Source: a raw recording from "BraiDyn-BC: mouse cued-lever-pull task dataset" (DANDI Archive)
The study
Water-restricted, head-fixed mice (25 in all) learned over 15 sessions to pull a lever with the right forelimb within 1 s of a tone, and hold it, for water. The collection links cortex-wide activity to movement and behavioural change.

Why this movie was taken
It is one of many task recordings, not chosen for its content. Awake female VGluT1-Cre::Ai162 mouse, 159 days old, training day 4 (52 of 76 trials rewarded). GCaMP6s in excitatory neurons reports population calcium, not single cells, imaged wide-field through intact skull. Left panel: blue-excited fluorescence, fixed contrast. Right: blue minus violet dF/F against each pixel's 25th percentile in the clip, -7.0% (black) to +29.7% (white); some blood-flow signal may remain on vessels. Olfactory bulbs top, visual cortex bottom, left hemisphere left; the picture may be mirrored. 199 frames, 0-59.4 s, about 0.3 s each (9 raw frames averaged), so faster events are blurred. No scale. Tones with successful pulls: 3.9, 42.9 s; water: 4.4, 43.3 s. Longest pulling bouts: 4.3-8.7, 26.7-29.8, 43.3-47.0, 49.2-51.8 s; brief pulls and licks occur between. Longest licking: 3.8-9.7, 43.1-48.0 s. Body movement is from a load sensor.

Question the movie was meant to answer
Where and when does dorsal cortical activity change, if at all, around tones, pulls, licks, water and other movement?

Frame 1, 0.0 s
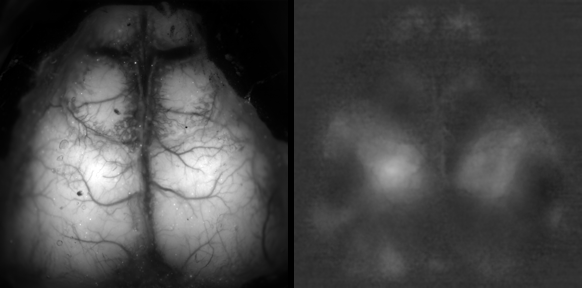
Before the first tone (due at 3.9 s), this cortex is already active, in a regional and roughly bilateral pattern. The GCaMP6s signal is raised in a patch of mid-parietal cortex in each hemisphere, probably the limb and trunk somatosensory areas. It is strongest in the left patch, which extends forward and sideways, and the right patch is broader and weaker. Frontal motor cortex sits close to its own baseline, while a posterior spot in left visual cortex and the olfactory bulbs are slightly raised.

The glutamatergic neurons of the dorsal cortex carry the sensor. When they fire, calcium enters and GCaMP6s brightens, so each pixel pools many cell bodies, dendrites and axons. The raw image shows the two hemispheres divided by the midline sinus, with surface vessels absorbing light over them. In other work, thalamic input drives sensory areas, motor areas help shape forelimb and tongue movements, and callosal axons link the hemispheres, so movement often engages wide, bilateral territories.

The recording will probe how tone, pull, lick and water engage these areas on day 4 of learning. The lever record has a pull just ending as the clip opens, so the present limb activity may be its movement feedback plus slow sensor decay. Posture or spontaneous fluctuation remain possible; one frame cannot separate these.

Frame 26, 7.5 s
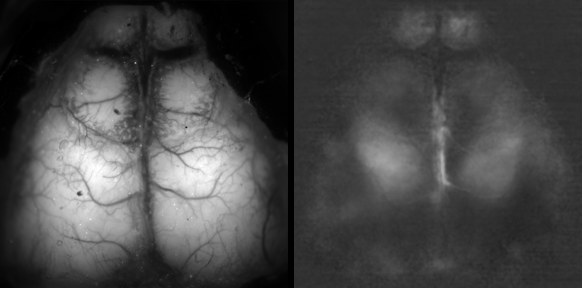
The cortex moves from a quiet-limb state into broad activation around the rewarded pull, then settles to a narrower somatosensory pattern while pulling and licking continue. The early parietal activity fades by about 2.4 s. Visual cortex starts rising at about the same time, and by 3.6 s, before the tone, both sides are up, the left most strongly (about 20% against 8%), with weaker lateral and medial frontal activity, while the parietal patches are below baseline. The tone therefore cannot have started this; an arousal shift while the limbs are still is one possible cause.

Frontal and anterolateral cortex, probably including mouth motor areas, brighten in the sample beginning at 3.9 s, just as licking (3.8 s) and the tone (3.9 s) begin and before lever or water (4.3 and 4.4 s). Tone, lick onset or pull preparation can thus explain the start, but reward cannot. Limb cortex follows, climbing from 4.2 to 4.8 s as the pull develops. Frontal and visual signals mostly subside by 6.3 s, whereas the parietal patches persist at 7.5 s, consistent with ongoing sensory feedback. The olfactory bulbs recover from a dip to above baseline, perhaps with changed sniffing. The brightening midline sinus probably reflects residual blood-flow signal rather than firing.

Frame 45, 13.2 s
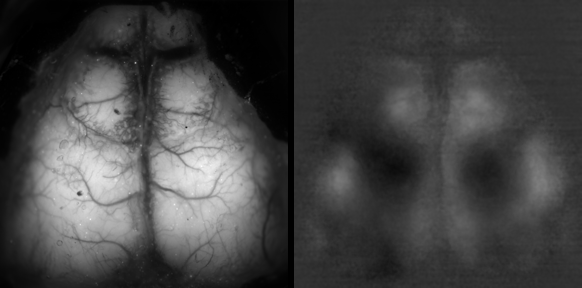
Once the long pull (to 8.7 s) and licking (to 9.7 s) end, the cortex leaves its limb-dominated pattern and swings between opposed regional states. The parietal limb patches stay active through 8.4 s, weaken by 9.3 s and lose their peak by 10.2 s, consistent with limb feedback ending. The sinus signal fades alongside them.

At 11.1 s, excitatory populations in medial frontal cortex and in lateral somatosensory cortex, probably whisker areas, jump together in both hemispheres, to about 12% and 17%, while the parietal patches sit below baseline. In other work, whisker deflection lights the same pair, barrel cortex and then a medial frontal whisker motor area (PMC6859494). Licking (11.3-11.8 s) and a brief pull (11.4-11.6 s) start just afterwards, so this activity leads the recorded movement rather than answering feedback from it. By 12.0 s the limb patches are slightly raised, which fits brief feedback, and by 12.3-12.6 s frontal and lateral cortex drop below baseline. The frontal-lateral pattern returns, weaker, at 13.2 s with no pull or lick recorded. Whisking or other facial movement is a likely partner of this state but is not recorded. The parietal dip, also seen at 3.6 s, may reflect less limb input or active inhibition; excitatory calcium alone cannot tell.

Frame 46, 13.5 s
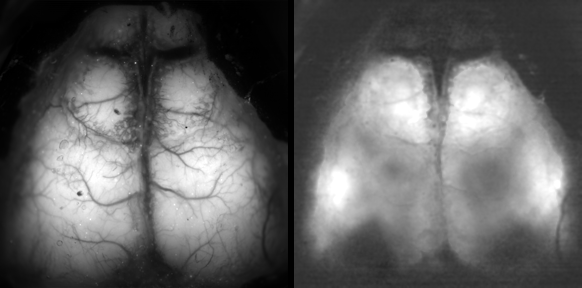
The excitatory cortex switches into near-global activation within one 0.3 s sample, building on the frontal and lateral foci already present at 13.2 s. Frontal motor and lateral somatosensory populations, probably including whisker or mouth areas, rise most in both hemispheres, from about 8% to 28%, at the display ceiling in places. Midline posterior cortex, probably retrosplenial, rises too. The parietal limb patches climb from below to above baseline yet remain relative lows, while both visual cortices and the olfactory bulbs stay near baseline. That sparing argues against a field-wide light change.

So many areas rising together suggests shared drive, probably thalamic and neuromodulatory input with callosal and other corticocortical spread; the order of recruitment is too fast to resolve here. No tone, pull or lick has been recorded since 11.8 s, so the burst does not follow a recorded action. Movement preparation, whisking or facial movement could drive it, as could the abnormally large, brief, bilateral anterolateral events described in some GCaMP6 mouse lines (PMC5604087). Unlike at 3.6 s, visual cortex does not join, so these are different states.

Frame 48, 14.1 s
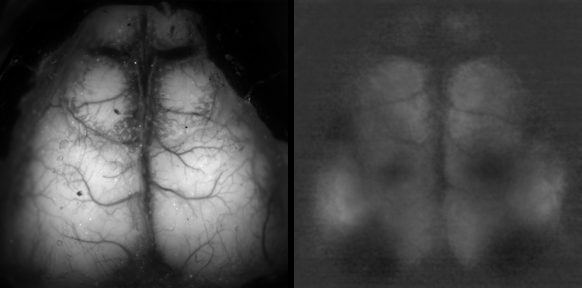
The cortex-wide excitatory burst collapses almost as fast as it arose, so its driver was probably brief. In both hemispheres, GCaMP6s in frontal motor and lateral somatosensory cortex falls to about 60% of its peak by 13.8 s and to about a quarter by 14.1 s. What remains has the same frontal, lateral (probably whisker or mouth) and midline posterior layout.

This drop is quick for GCaMP6s, so population firing probably fell sharply by about 13.5 s, perhaps through recurrent inhibition or the end of shared input; incomplete blood-flow correction could steepen it.

A very brief pull and lick contact are recorded at 13.8 s, as the burst is already fading. The burst therefore comes just before this movement, which fits preparation or a wider facial and body movement that also touched lever and spout, rather than feedback from the pull. The parietal limb patches, only briefly lifted, return to or below baseline, the right slightly lower, and visual cortex also dips below. Unlike after the rewarded pull, no parietal activity outlasts the frontal response, as expected if the pull was too short to give sustained limb feedback.

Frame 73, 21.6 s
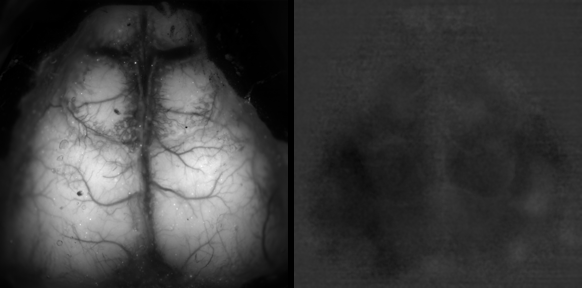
The excitatory cortex swings from deep quiet into a second frontal-lateral burst and then a limb-led phase, around brief pulls and licks but no tone or water. From 14.7 to 15.6 s, somatosensory and adjoining motor populations in both hemispheres fall to the display floor in places. Body movement is near its lowest (0.2 of the session mean), so withdrawn limb input probably contributes, though delayed blood-flow residue from the 13.5 s burst could deepen the dip. Cortex between whisker and visual areas recovers first, by 15.6 s. At 16.2 s, with a brief pull and licks, frontal and lateral cortex rise before limb cortex, which leads at 16.8 s and fades by 17.7 s.

At 18.3 s, as another pull (18.3-19.0 s) begins without licks, frontal and lateral somatosensory GCaMP6s leaps from about baseline to 20% within one sample, nearly equally on both sides. It is still high at 18.6 s and falls to about 7-8% by 18.9 s. The parietal patches are just below baseline at the leap, so limb feedback cannot start it. They stand out only afterwards, at 19.2 s, which fits feedback from the pull. At 20.4 s, during the next pull and licks (20.0-20.5 s), activity extends into anterolateral cortex, probably mouth or forelimb areas. By 21.6 s both hemispheres sit slightly below baseline.

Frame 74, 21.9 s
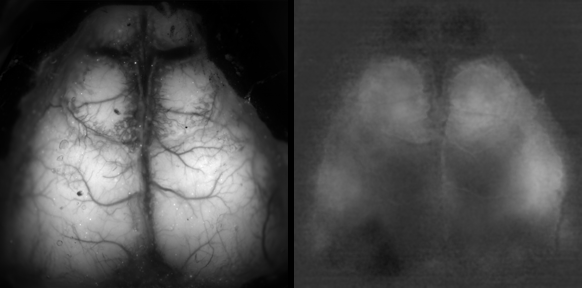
The excitatory cortex re-enters its frontal-lateral state within a single 0.3 s sample. From mostly below baseline, GCaMP6s rises across frontal motor cortex in both hemispheres and in lateral somatosensory cortex, probably whisker or mouth territory. The right lateral focus is strongest (about 15%) and the left clearly weaker (about 8%). The parietal limb patches only recover to just above baseline, so they stand out as relative lows between the active areas. Left visual cortex and the olfactory bulbs dip slightly below baseline.

This is the layout of 11.1, 13.5 and 18.3 s, though weaker than the last two, so it is a recurring network state rather than a one-off. Faint spots in right lateral and medial frontal cortex at 21.6 s may be its start. In other work, whisking engages barrel cortex mainly through thalamus and secondary somatosensory cortex (PMC10860602), so whisking or facial movement could produce this; stronger input from one side might explain the asymmetry. No tone, pull or lick is recorded after 20.5 s, so nothing in the event record triggers it, and movement that the lever and spout do not sense, or an internal discharge, remains possible.

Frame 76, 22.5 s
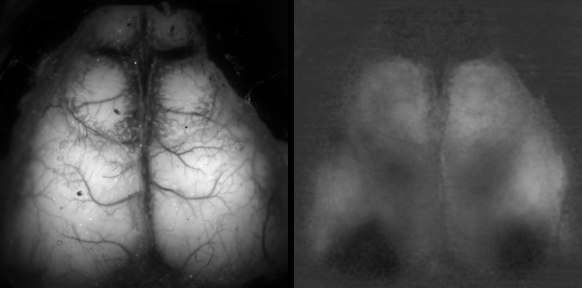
The frontal-lateral state peaks and collapses within 0.6 s, while both visual cortices go the other way. At 22.2 s, excitatory populations in frontal motor and right lateral somatosensory cortex approach the display ceiling. The parietal limb patches are carried above baseline but stay relative lows. By 22.5 s frontal and lateral GCaMP6s has fallen to roughly its 21.9 s level, with the right still stronger. The event thus resembles the 13.5 s burst; the weaker layout at 21.9 s was only its rising phase.

Visual cortex sinks step by step, left first and then both sides, and is deepest as the burst fades. A similar dip followed the 13.5 s burst, so the two may be linked: visual firing probably drops through local inhibition or reduced thalamic drive. In other work, movement or sound can suppress visual cortex. Vessel residue, seen as a bright midline vessel and its branch at 22.2 s, may also contribute, perhaps through slight brain movement. The trigger remains unidentified.

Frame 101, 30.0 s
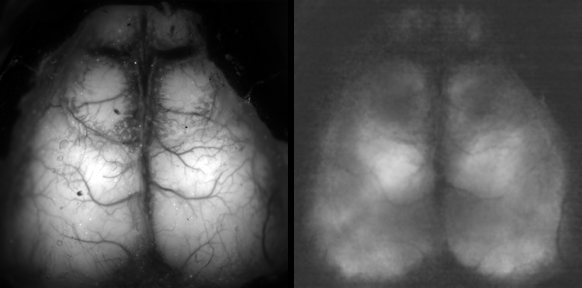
The limb cortex goes from silence to its strongest response so far during a long pull with no tone or water, so reward is not needed to recruit it. It is first recruited more modestly: after the burst ends, a brief pull with licks (23.0-23.7 s) is accompanied by rising limb activity, right first and then both sides, up to about 10% by 24.6 s, while lateral somatosensory cortex stays slightly below baseline.

At 26.4 s, just before the next pull (26.7-29.8 s), both parietal limb patches are deeply below baseline, as at 3.6 s, which fits still limbs. Self-initiated pulls in other mice also follow reduced body movement and a negative cortical phase (PMC9671502). At pull and lick onset, 26.7 s, frontal cortex rises first, to about 6%; limb cortex is only weakly raised at 27.6 s. From 27.9 s it climbs steeply, the left reaching about 28% against 18% on the right near 29 s, with paired medial frontal foci, as body movement doubles. Holding alone therefore explains the response poorly; vigorous movement probably adds motor drive and limb feedback. Left dominance fits right-forelimb use if the image is not mirrored.

Visual and lateral populations rise in both hemispheres from 29.4 s, late in the bout, perhaps through arousal or body movement, and remain raised at 30.0 s.

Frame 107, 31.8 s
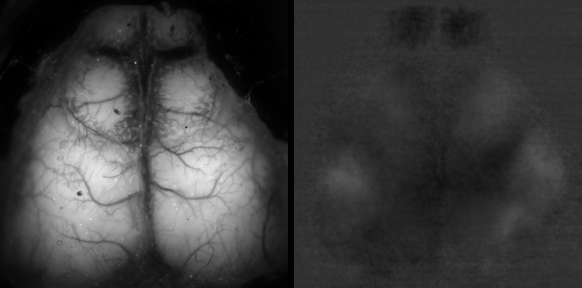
The excitatory cortex hands over from the limb-dominated state to a weak frontal-lateral one, over about 1.5 s rather than in an abrupt burst. The parietal limb patches fade steadily once the pull ends at 29.8 s. The right is near baseline by 31.2 s while the left lingers to 31.5 s, and by 31.8 s both are below baseline, the right more deeply. That fits limb feedback ending plus sensor decay, with the stronger left response lasting longest. The visual rise fades too, so whatever drove it was brief.

Meanwhile lateral somatosensory cortex, probably whisker or mouth areas, becomes active: a left focus at 30.9 s, both sides by 31.2 s, peaking near 31.5 s. Because it rises as the limb patches fall, it is new firing, not leftover calcium. Frontal patches become clear slightly later, which hints at sensory input leading. The olfactory bulbs sink below baseline, as in the 21.9 s event, perhaps through altered sniffing or residual blood flow.

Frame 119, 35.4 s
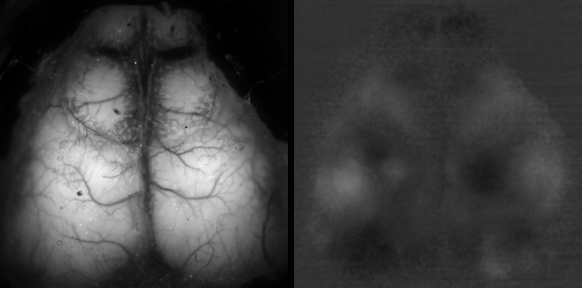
The excitatory cortex runs through a full cycle in about 3 s around a brief pull: limb silence, broad activation, a limb-only phase, then the frontal-lateral state again. At 32.4 s the limb band is below baseline in both hemispheres, as before the pull at 26.7 s, and visual cortex dips too. Licking and a short pull follow (32.6-33.0 s). Anterolateral cortex, probably mouth or forelimb motor territory, leads slightly at 32.7 s, and by 33.0 s frontal motor, limb and lateral populations are active together. By 33.6 s medial frontal cortex is falling while the parietal limb patches brighten further, so they must still be firing rather than just holding old calcium. At 34.2 s they stand nearly alone, with a right lateral focus.

This repeats the rewarded pull's order, frontal fading before parietal, without reward or a long pull. Limb feedback and posture adjustment outlasting the lever movement would fit; the near-equal patches suggest that more than the right forelimb is involved.

Activity is patchy and weak at 34.8 s. By 35.4 s frontal and lateral cortex have risen and the right limb patch has dropped below baseline, while a small left limb spot persists. As at 31.8 s, this state follows limb activity, perhaps whisking after movement; no pull or lick is recorded.

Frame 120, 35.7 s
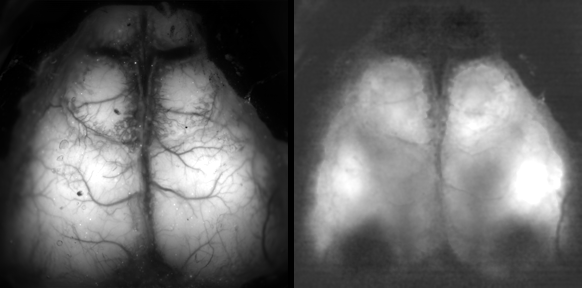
The excitatory cortex erupts into a fourth large frontal-lateral burst within one 0.3 s sample, the weak state at 35.4 s having been its lead-in. GCaMP6s rises strongly across frontal motor cortex in both hemispheres and in lateral somatosensory cortex, probably whisker or mouth areas. The right lateral focus reaches the display ceiling, although the left was ahead at 35.4 s. The larger population therefore need not start first, and the side bias may reflect uneven sensory input.

The parietal limb patches are lifted from near baseline to about 16% but remain relative lows, as at 13.5 and 22.2 s, so limb input is unlikely to be the main driver. Body movement is low (0.2 of the session mean) and no tone, pull or lick is recorded since 33.0 s, so the burst is not a response to a recorded action. Whisking, facial movement, preparation or an internally generated discharge, spread through thalamic and corticocortical connections, fit better.

Both visual cortices and the olfactory bulbs stay at or below baseline. Left visual cortex was already low at 35.4 s, so its suppression begins before the burst peaks rather than simply following it.

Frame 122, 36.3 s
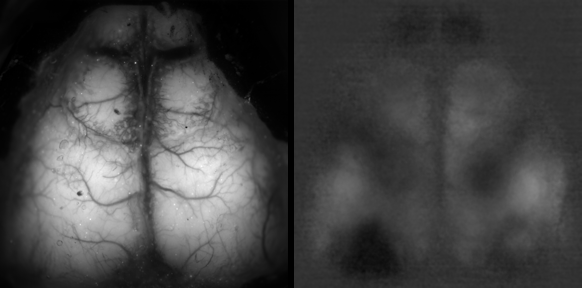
The fourth frontal-lateral burst shuts off within about 0.6 s, with the same course as the 13.5 s burst. At 36.0 s, excitatory populations in frontal motor and lateral somatosensory cortex are still well above baseline in both hemispheres, at roughly 70% of their peak; by 36.3 s only weak frontal activity (about 4%) and paired lateral foci remain, the right stronger. Samples of 0.3 s cannot show whether firing stopped at once or continued briefly, because a burst that starts late in one sample keeps the next one high. The overall drop is fast for GCaMP6s, so shared drive was probably short, perhaps ended by inhibition; blood-flow residue could exaggerate the speed.

The parietal limb patches fall back to about baseline, again with no lasting limb response and no recorded pull or lick. The visual cortices now part: the left deepens to about 5% below baseline while the right largely recovers, with a small raised spot. Visual suppression therefore cannot be purely a global signal; local inhibition or side-specific thalamic input probably contributes.

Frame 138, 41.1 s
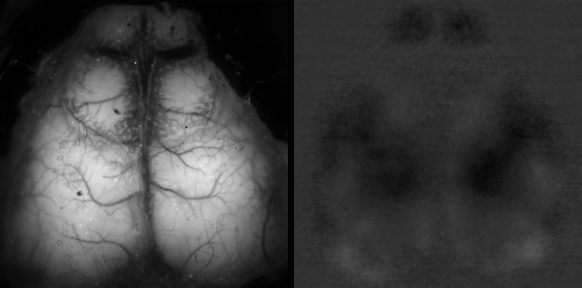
The excitatory cortex moves from the frontal-lateral state into a limb-led episode lasting about 3 s, built around two short pulls, then falls quiet before the next rewarded tone. After a near-silent moment at 36.6 s, a pull with licks (36.6-37.1 s) begins about 1 s after the burst. Both parietal limb patches rise with it, to about 9% by 37.2 s, while lateral cortex dips slightly. They strengthen between pulls, to about 24% left and 18% right at 38.1 s, so body or posture movement beyond the lever, also high on the load sensor, probably adds feedback. With the second pull and licks (38.5-39.2 s) activation broadens through 38.7-39.0 s, adding paired medial frontal foci, anterolateral and lateral cortex, with left limb cortex strongest. Limb activity thus precedes clear frontal recruitment here, unlike at the first rewarded pull.

At 39.6 s active left cortex surrounds a quieter lateral island where the 36.3 s focus lay. This suggests limb and probable whisker populations alternate, perhaps through competing input or inhibition.

Activity collapses by 40.2 s, and by 41.1 s both limb patches are below baseline, the right deeper, fitting still limbs. The olfactory bulbs rise and fall too, perhaps with sniffing.

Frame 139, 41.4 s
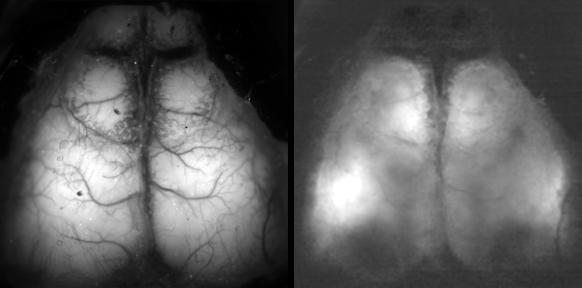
The excitatory cortex fires a fifth large frontal-lateral burst within one 0.3 s sample, about 1.5 s before the rewarded tone, so that tone cannot be the trigger. No pull or lick is recorded since 39.2 s. The left now dominates: the left lateral somatosensory focus, probably whisker cortex, reaches the display ceiling (about 28% against 20% on the right), and left medial frontal cortex is the next strongest. The right hemisphere shows the same layout more weakly. The 22.2 and 35.7 s bursts favoured the right and the 13.5 and 18.3 s bursts were nearly equal, so the bias probably follows uneven input, such as whisker contact on one side, rather than a fixed optical difference. Lateral and frontal foci being strongest in the same hemisphere fits the barrel-to-motor-cortex connections known from other work (PMC6859494), with callosal spread or weaker input on the other side.

The parietal limb patches rise from below to above baseline but remain relative lows, again arguing against limb-led drive. Visual cortex stays near baseline and the olfactory bulbs do too. Frontal and lateral cortex were near baseline at 41.1 s, so a visible lead-in is not required.

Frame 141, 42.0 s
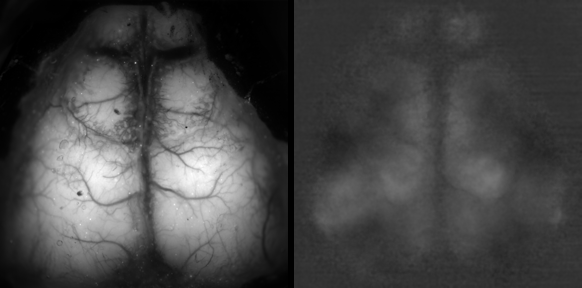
The fifth burst collapses within 0.6 s, but this time it briefly leaves the parietal limb cortex as the most active territory. At 41.7 s, excitatory populations in left lateral somatosensory and medial frontal cortex have already lost nearly half of their peak, shrinking the left bias, while visual cortex is slightly below baseline in places. By 42.0 s visual cortex is back near baseline, and only weak frontal and lateral remnants are left.

The limb patches fall more slowly than their neighbours, from about 11-14% to 7-8% while frontal cortex drops from above 20% to about 2%, so they become relative highs, with the right slightly stronger. Uniform sensor decay would have kept them relative lows, so some limb firing probably continues, perhaps from a posture shift or small limb movement; no pull or lick is recorded. The 13.5 and 35.7 s bursts instead ended with limb cortex at or below baseline, so the burst does not dictate what follows. Anterolateral cortex, probably face or mouth areas, has fallen to near or below baseline in both hemispheres, and the olfactory bulbs rise slightly, perhaps with sniffing. All this precedes the 42.9 s tone.

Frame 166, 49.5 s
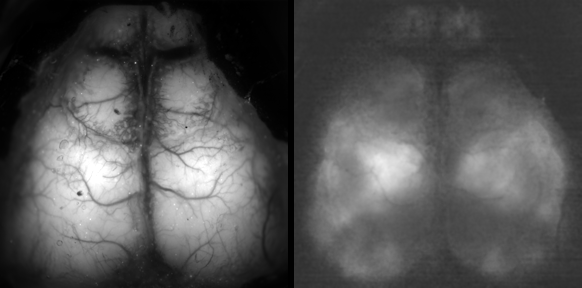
The cortex runs a second rewarded trial in sequence: a quiet trough with early anterolateral activity, broad sensorimotor activation, then a limb-dominated state. Limb activity is gone by 42.3 s, and most cortex sinks below baseline through 42.9 s. Against this trough, paired anterolateral frontal foci appear at 42.6 s, before the tone (42.9 s), water (43.3 s) or any recorded lick. They lie where the tongue-jaw motor area is mapped in other work, where pre-stimulus activity accompanied small preparatory jaw movements (PMC6859494), so anticipation or mouth movement fits and neither tone nor reward started them. They weaken at the tone, then climb from 43.2 s with licking and the pull, reaching about 13% at 43.8 s.

By 44.4 s limb, frontal and visual populations are active together, while part of left lateral cortex falls below baseline, perhaps through competition or inhibition. The sinus brightens again, probably blood-flow residue. At 45.6 s activity forms paired bands from the parietal patches into probable forelimb and mouth cortex, with medial frontal cortex low. The patches intensify by 47.1 s, so firing is sustained.

As pulling and licking stop, the right limb patch weakens by 48.3 s while lateral cortex fills in. Left limb cortex re-brightens at 48.6 s, before the next recorded pull (49.2 s), and stays well above the right, fitting preparation or movement of the right forelimb if unmirrored.

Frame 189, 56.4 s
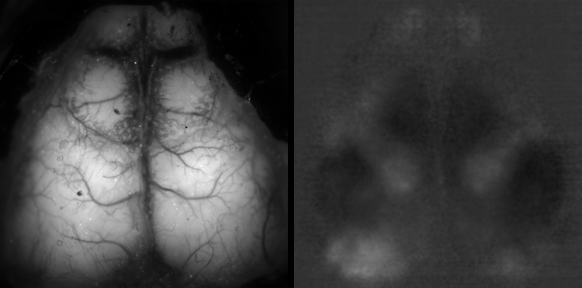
The cortex shifts from a limb-led state into one dominated by visual cortex, which outlasts the 49.2-51.8 s pull, and is then re-engaged by another short pull. From 50.7 s, both visual cortices and neighbouring posterior areas rise abruptly during the pull, along with the olfactory bulbs, while left limb cortex stays raised and the right becomes diffuse. The left visual cortex peaks near 51.0 s and the right near 52.2 s, both at about 28%. Visual cortex remains strongest at 52.8 s as limb activity fades, so its drive is not simply limb feedback. Arousal, eye movement or body movement could contribute; in other work, arousal raises or lowers visual activity depending on conditions. Blood-flow residue may add to it.

By 53.7 s the visual signal has fallen sharply, to about 8% left and 3% right, and limb cortex is near or below baseline. Licking (54.0-54.9 s) and a short pull (54.2-54.7 s) bring a second, smaller visual rise to about 16% with lateral cortex, then a bilateral limb-to-anterolateral band by 55.2 s, as expected for limb and mouth engagement. By 56.4 s medial frontal and lateral somatosensory cortex are below baseline, the limb patches are faintly raised, and visual activity survives mainly on the left, showing that these territories can be quieted separately.

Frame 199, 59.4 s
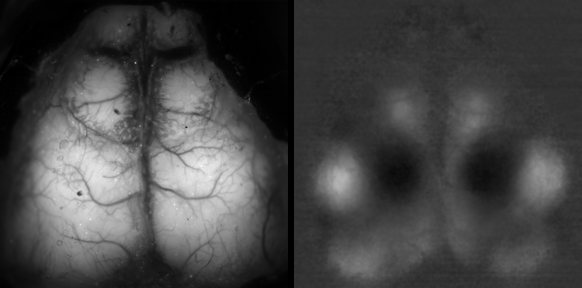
The excitatory cortex ends the clip by building a sustained frontal-lateral state while its limb areas fall silent. A last short pull and lick (56.7-56.9 s) come with weak activity linking limb, anterolateral and lateral cortex in both hemispheres at 57.0 s, and the visual peak has moved from left to right, so each visual cortex can be driven separately. Limb activity is gone by 57.9 s, when a left lateral focus, probably whisker cortex, appears with faint medial frontal spots. The right lateral focus follows by 58.5 s and approaches the left by 59.4 s (about 11% and 15%).

Unlike the large bursts, which reach 20% or more within 0.3-0.6 s, this grows over about 1.5 s and leaves the parietal limb patches 4-5% below baseline. The load sensor reads its lowest body movement of the clip (0.0 of the session mean) and no pull or lick is recorded, so the limbs are probably still. Sustained whisking would fit, with the whisker sensory and medial frontal whisker motor areas rising together; withdrawn limb input or local inhibition could deepen the silence. Right visual cortex dips below baseline at 58.8 s, then recovers as lateral activity grows, so visual suppression is not a fixed part of this state.

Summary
The dorsal cortex's excitatory neurons work as coupled territories that switch between a few largely bilateral states; GCaMP6s reports their pooled calcium. In the limb-led state, parietal limb somatosensory patches dominate (0.0, 7.5, 28.8, 38.1, 47.1 s). Their signal follows body movement closely (correlation 0.84 across 2 s averages), as expected for movement feedback, and tends to be low just before pulls. In the frontal-lateral state, probable whisker or mouth cortex and frontal motor cortex rise together. It appeared as five large, brief bursts of about 20% or more (13.5, 18.3, 22.2, 35.7, 41.4 s), each largely over within about 0.6 s of its peak, and as smaller or slower episodes (11.1, 31.5 s). The last, building from 57.9 to 59.4 s, left the limb patches silent between active neighbours. Visual cortex had its own timing, rising before the first tone (2.4-3.6 s), dominating at 51.9-52.8 s and rising again at 54.3 s. Quiet troughs separated states (15.3, 21.6, 26.4, 42.6 s). Shared thalamic, neuromodulatory and callosal drive probably links these areas, but the movie does not show the routes.

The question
Partly. Activity clearly changes around both rewarded pulls: limb, frontal and visual cortex rise by 5.1 and 44.4 s, and limb cortex stays active at 7.5 and 47.1 s. Neither rise needs reward to begin: frontal and anterolateral cortex brighten at 3.9 s, with lick onset and tone but before lever and water, and paired anterolateral foci appear at 42.6 s, before the second tone. Unrewarded pulls also recruit limb cortex, strongly in the long bout (27.9-29.1 s) and around the short ones (33.6, 37.2 s). Left limb cortex averages higher than right in all four long pulls, fitting right-forelimb use if unmirrored. Tone, pull, lick and water still cannot be separated with two overlapping successful trials at 0.3 s sampling. The strongest frontal activity falls outside tones and long pulls, but not outside movement: four of the five large bursts come at or up to 1 s before a short pull (13.8, 18.3, 23.1, 36.7 s); the fifth precedes the rewarded pull by 1.9 s.

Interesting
1. The frontal-lateral bursts change side: right stronger at 22.2 and 35.7 s, left at 41.4 s. Similar sharp events occur in this mouse's clips from days 3 and 11, again followed by a pull within 1 s more often than chance, but not in single clips from two other mice of the same genotype. They could be whisking, facial movement or pull preparation. Their size, brevity and bilateral anterolateral spread also resemble the epileptiform-like events reported in some GCaMP6 lines (PMC5604087), which did not test this line's reporter. The pattern is clear; the cause is uncertain. Full-rate imaging with face video and electrical recording would separate them.

2. Limb and lateral cortex often oppose each other (11.1, 31.8, 39.6, 59.4 s), although the large bursts tend to lift both and over the whole clip their signals correlate weakly and positively. This could mean alternating sensory input or mutual inhibition. I am fairly sure of the episodes, not the mechanism. Whole-session correlations with limb and whisker tracking, then local silencing or interneuron imaging, could test it.

3. Visual cortex rises around 3.6 and 51.9 s, and its two sides part at 36.3 and 57.0 s. Arousal might explain the shared rises, and eye-specific input or eye movement the differences. My confidence is moderate, because blood-flow residue may contribute. Pupil and eye tracking, repeated in darkness, would test it.

